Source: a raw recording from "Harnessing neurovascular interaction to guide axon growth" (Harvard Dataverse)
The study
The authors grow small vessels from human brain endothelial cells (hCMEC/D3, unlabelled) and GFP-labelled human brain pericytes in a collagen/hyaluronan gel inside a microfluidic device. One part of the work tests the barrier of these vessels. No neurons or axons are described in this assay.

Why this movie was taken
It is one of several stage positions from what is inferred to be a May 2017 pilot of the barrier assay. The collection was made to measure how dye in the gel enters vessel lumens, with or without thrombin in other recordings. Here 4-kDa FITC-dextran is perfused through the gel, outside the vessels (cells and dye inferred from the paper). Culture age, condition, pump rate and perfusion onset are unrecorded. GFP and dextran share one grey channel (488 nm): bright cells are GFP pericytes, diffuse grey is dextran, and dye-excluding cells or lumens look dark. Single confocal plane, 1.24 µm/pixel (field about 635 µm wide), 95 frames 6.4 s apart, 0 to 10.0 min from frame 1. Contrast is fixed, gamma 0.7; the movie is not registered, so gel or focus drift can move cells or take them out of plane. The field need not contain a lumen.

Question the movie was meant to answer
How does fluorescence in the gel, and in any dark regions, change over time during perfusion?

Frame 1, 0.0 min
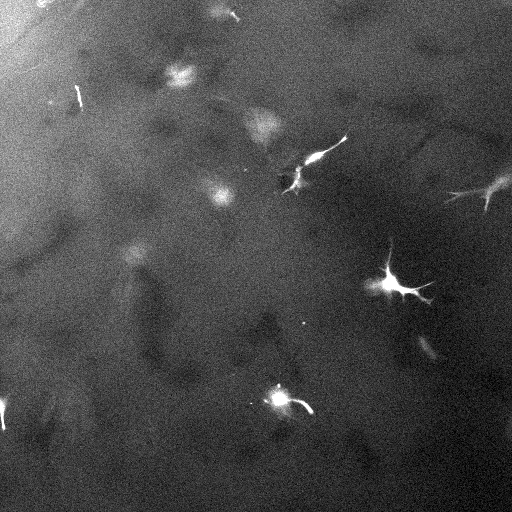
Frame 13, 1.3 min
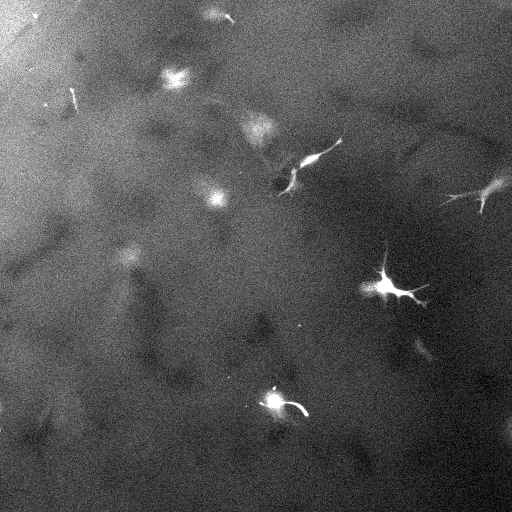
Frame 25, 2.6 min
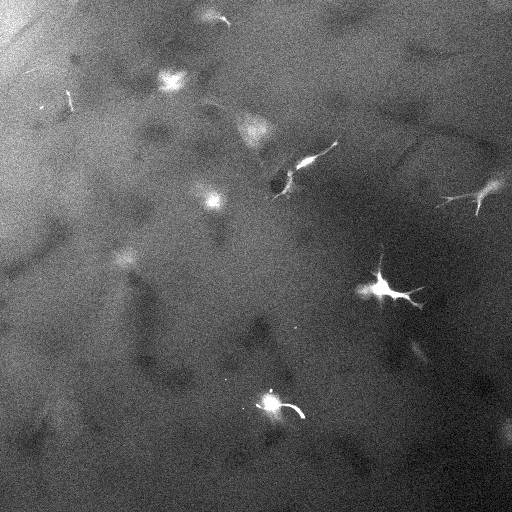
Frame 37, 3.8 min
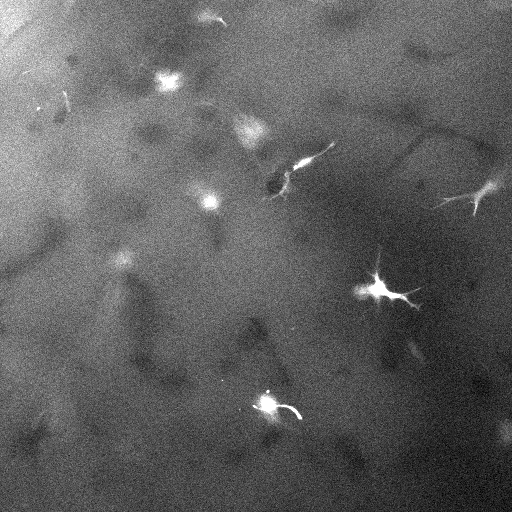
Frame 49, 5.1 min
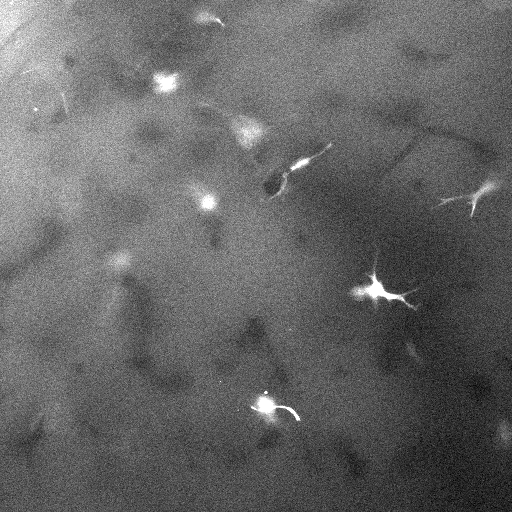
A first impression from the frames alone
GFP cells and the dark oval line up on a diagonal that continues into the dim band: a hidden pericyte-lined vessel?. Seen: about five of the roughly eleven GFP objects, plus the oval, lie close to one diagonal crossing most of the field. In its lower half this diagonal coincides with the dim band, whose upper end starts at the oval. Known: pericytes line up along endothelial tubes, and a dye-excluding body just outside the plane would shade a confocal slice softly. Inference: a vessel or cord wider than the sharp strands may run just above or below the plane, with the oval where it meets the plane. That would explain both the band and the two pericytes converging on the oval. Chance alignment is possible with so few cells, and the sharpening pericyte sits somewhat off the line.

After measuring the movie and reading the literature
Pericyte line beside dim band fits chance
Six of about fourteen glowing support cells and a dark spot lie roughly on one diagonal, but scattered cells often line up about this well, and the nearby dim band is very wide and centred to one side, so this one-plane movie gives no good evidence of a hidden vessel.

The decisive test, a z-stack with an endothelial marker, does not exist for this field, so a hidden vessel can be unsupported but not excluded.

The first reader saw pericytes on a diagonal running into a dim band. The cells are there: 6 of 14 marked GFP positions, plus the dark oval, lie within 17.5 um of one line. Sparse points often contain such a line. For GFP cells alone, random layouts do as well 20-81% of the time. Counting the oval, which touches one of the cells, the range is 4-47%, and 2.7% for the corridor fitted to them. Automatic detection gives P=0.90, and the five other fields 0.32-0.79. The test is limited: with realistic scatter it finds a planted seven-cell line 94% of the time, but a six-cell line only 55%. Chance is a sufficient account, not a proven one.

The band is real and shows in single frames. It is 114-176 um wide at half height, with its minimum 53-61 um to the upper right of the cell line; the line runs inside the band, 9-38 um from its lower-left edge. Two of 13 GFP objects fall inside the band (1.3 expected) and none in its core. Two also fall in the narrow corridor along it (P=0.037), but that corridor was drawn through them. Lumens in the paper measure 12-13 um; defocus could widen a shadow, so width counts against a vessel without ruling it out.

The reader's refutation test was whether the band stays with the camera. The result is mixed, mostly against: trough and lower-left edge follow the cells' 24 um drift, while the upper-right edge moves only about 7 um in the camera. The dimness therefore seems largely bound to the gel. In sibling field03 a similar band does not follow a drifting cell, and dev5 field09 has another; neither field shows GFP alignment beyond chance. Bands need not share one cause.

Over the recording the band brightens 2.7-2.95-fold, its flanks 2.2-2.6-fold, and a dim non-band patch 2.67-fold. Late-arriving dye would explain this; that is inference, because the black level is unknown.

Pericyte recruitment to endothelial tubes is known. The source identifies vessels by lumens in z-stacks, and the passages read do not describe this pattern. The geometry is partly as described; the vessel reading is not supported. The likeliest account is chance alignment beside uneven dye, and nothing is left as new.

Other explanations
1. Hidden pericyte-lined vessel or cord just out of plane (first reader). About 8%. FOR: gel-bound trough and near edge; line inside the half-height limits; pericyte recruitment to endothelial tubes is known; P=0.027-0.044 with the oval at some tolerances. AGAINST: GFP cells alone within chance; 0 of 13 in the trough core; trough 53-61 um off the line; band does not narrow while some cells sharpen and others fade (whole band 148 to 157 um).

2. Camera- or device-fixed shading as the whole cause. About 4% here. FOR: upper-right edge moves only about 7 um in the camera; in field03 the upper band's left edge stays at column 218 while one cell moves -14 px; bands in two devices sit at similar columns (256-296 and 275-315). AGAINST: here the trough moves 28 um and the lower-left edge 25 um, near the 24 um drift; field03's other band positions move rightwards or not at all, and this field has no dip at those columns.

3. Large endothelial aggregate or uneven gel, unrelated to the cell line. About 8%; overlaps with the preferred account. FOR: mostly gel-bound, broad, soft. AGAINST: no body resolved in the plane.

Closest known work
Nearest: PMC6379421 (passages opened). Same cells, gel and dye; vessels identified by 12-13 um lumens in z-stacks, not by a 114-176 um dim band beside cells.
PMC11219904 (passages opened): GFP-labelled pericytes (human brain vascular pericytes) recruited to endothelial tubes in 3-D collagen; the principle used by the first reader, with other endothelial cells and no dye-shadow inference.
Not opened: PMC12910996, PMC11560913, self-assembled endothelial-pericyte networks; PMC6168557, shadows in light-sheet imaging, another geometry.
Left as new: nothing. The only distinct element, a vessel inferred from a pericyte line plus dim band, is not supported.

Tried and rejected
Camera-fixed illumination as the whole cause: disfavoured here, with one ambiguous edge.

Pure multiplicative shadow: band/flank ratio rises with upward curvature in four of four band boxes, but black level and flank choice are uncertain, and dark comparators differ (one curved up slightly, one down), so not excluded.

Dim-zone preference of GFP cells: the unmasked test in six fields gave P(lower)=0.76-0.998, but cell haloes raise local signal and bias it. With cells masked, main movie only, cells sit slightly dimmer than average, P=0.16. The six-field result is therefore not used as evidence.

PROCESSING: analysis used 5- or 10-frame averages (about 0.5-1 min), inverse gamma, smoothing and GFP masks. Averaging cannot make the band, which shows in single frames, but smoothing and masked-cell filling can broaden it, and one segment's late camera-frame minimum is unstable (-37 to -2 um) for that reason. The single optical plane puts cells at different depths onto one image, so an apparent line need not be a line in 3-D. The first late/early ratio map failed and was not used.

